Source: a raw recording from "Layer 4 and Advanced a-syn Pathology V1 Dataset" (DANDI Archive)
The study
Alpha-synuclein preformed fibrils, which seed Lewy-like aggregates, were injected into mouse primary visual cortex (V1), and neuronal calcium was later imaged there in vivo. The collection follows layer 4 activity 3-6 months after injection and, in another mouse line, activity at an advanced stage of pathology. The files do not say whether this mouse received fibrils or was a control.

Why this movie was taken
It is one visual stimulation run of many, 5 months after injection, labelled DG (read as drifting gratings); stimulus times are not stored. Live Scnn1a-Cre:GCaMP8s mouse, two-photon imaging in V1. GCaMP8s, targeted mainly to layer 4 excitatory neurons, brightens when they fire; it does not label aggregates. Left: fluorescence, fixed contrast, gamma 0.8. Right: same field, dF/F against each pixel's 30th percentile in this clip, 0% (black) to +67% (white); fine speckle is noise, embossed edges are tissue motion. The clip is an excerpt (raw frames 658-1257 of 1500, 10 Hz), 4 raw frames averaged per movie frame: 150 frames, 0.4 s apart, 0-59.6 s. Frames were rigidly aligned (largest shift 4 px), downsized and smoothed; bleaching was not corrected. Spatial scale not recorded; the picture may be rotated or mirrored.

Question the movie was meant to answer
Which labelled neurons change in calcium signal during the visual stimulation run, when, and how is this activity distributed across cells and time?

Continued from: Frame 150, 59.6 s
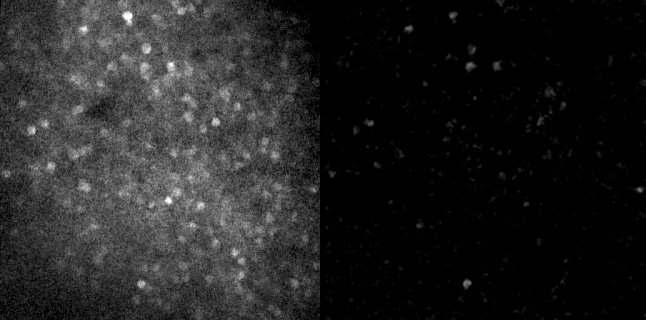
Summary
Layer 4 excitatory neurons in V1 integrate thalamic visual drive, local recurrent excitation and inhibition. GCaMP8s reports the resulting spiking as calcium that rises with bursts and fades as it is cleared. Over 59.6 s a sparse, scattered active set, roughly 8-16 of the 200 brightest somata at a time, turned over repeatedly.

About ten cells were active at 0.0 s and more joined by 0.8 s, but most of that set had quieted or weakened by about 8 s. A neuron near the lower corner was active from about 7 to 28 s, with lulls, and had faded by 32.4 s. A soma beyond the vessel-like gap dominated at 22.4-24.8 s and fired again from 42.4 s. An upper-edge neuron was active at about 7-15 s, returned at 28.0 s and stayed raised, with dips, almost to the end. Around these, other cells fired short bursts, and several fired again after clearing their calcium. At 59.6 s a soma near the lower edge was the brightest.

Activity was also paced: field-wide signal swung by about 6% on average with a 4.0 s period, and about a third of the somata, measured against their surroundings, followed it at different phases.

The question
Largely answered for which cells and when; partly for visual drive. Activity was sparse, spatially scattered and staggered, ranging from single bursts of a second or two to episodes lasting tens of seconds. The 4 s rhythm is strong in three of four grating runs examined (two mice) and absent from two spontaneous runs, one from this mouse. It is therefore probably the grating cycle, though stimulus times are not stored, so onset, offset and tuning cannot be assigned. The field-wide part scales with local brightness, as stimulus-paced neuropil would; moving gratings drive neuropil strongly in mouse V1 layer 2/3 (PMC5519560). Stimulus-linked tissue movement is not excluded, and abrupt changes such as those at 18.8-19.2 and 57.6 s remain unreliable. Firing outside the rhythm may be spontaneous. With treatment unknown and no aggregate label, the movie says nothing about synuclein's effect.

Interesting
1. The upper-edge neuron stayed above baseline for most of 28-59.6 s, dipping and rising again, often about 4 s apart. Repeated visual responses on top of recurrent drive, arousal, hyperexcitability or slow calcium clearance could explain this. I am confident of the persistence, less of the cause. Test with stimulus and running or pupil records, repeat runs, targeted electrophysiology, and later phospho-synuclein staining of that cell.
2. Some somata repeated after one cycle: the lower-edge soma at 54.8 and 58.8 s, a lower mid-field soma at 54.4 and 58.4 s. Preferred times formed two groups about 2 s apart in the cycle. Cells responding to grating onset and offset, or tuned to different phases, could explain this; confidence is moderate. Test by aligning to stimulus times and shuffling directions.
3. Neighbouring somata were sometimes co-active and sometimes alternated: the upper-middle pair around 10-16 s, two touching somata below the gap, and the soma beyond the gap and its neighbour at 56.8-59.6 s. Shared input with different tuning or local inhibition is possible; confidence is low because neuropil and focus contaminate neighbours. Test with neuropil-subtracted correlations and single-cell photostimulation.
4. A compact mid-lower soma was bright in raw fluorescence throughout, mostly with little dF/F. It may be quiet with much indicator, firing steadily, or poorly regulating calcium. Test with an activity-independent marker and pharmacological silencing.

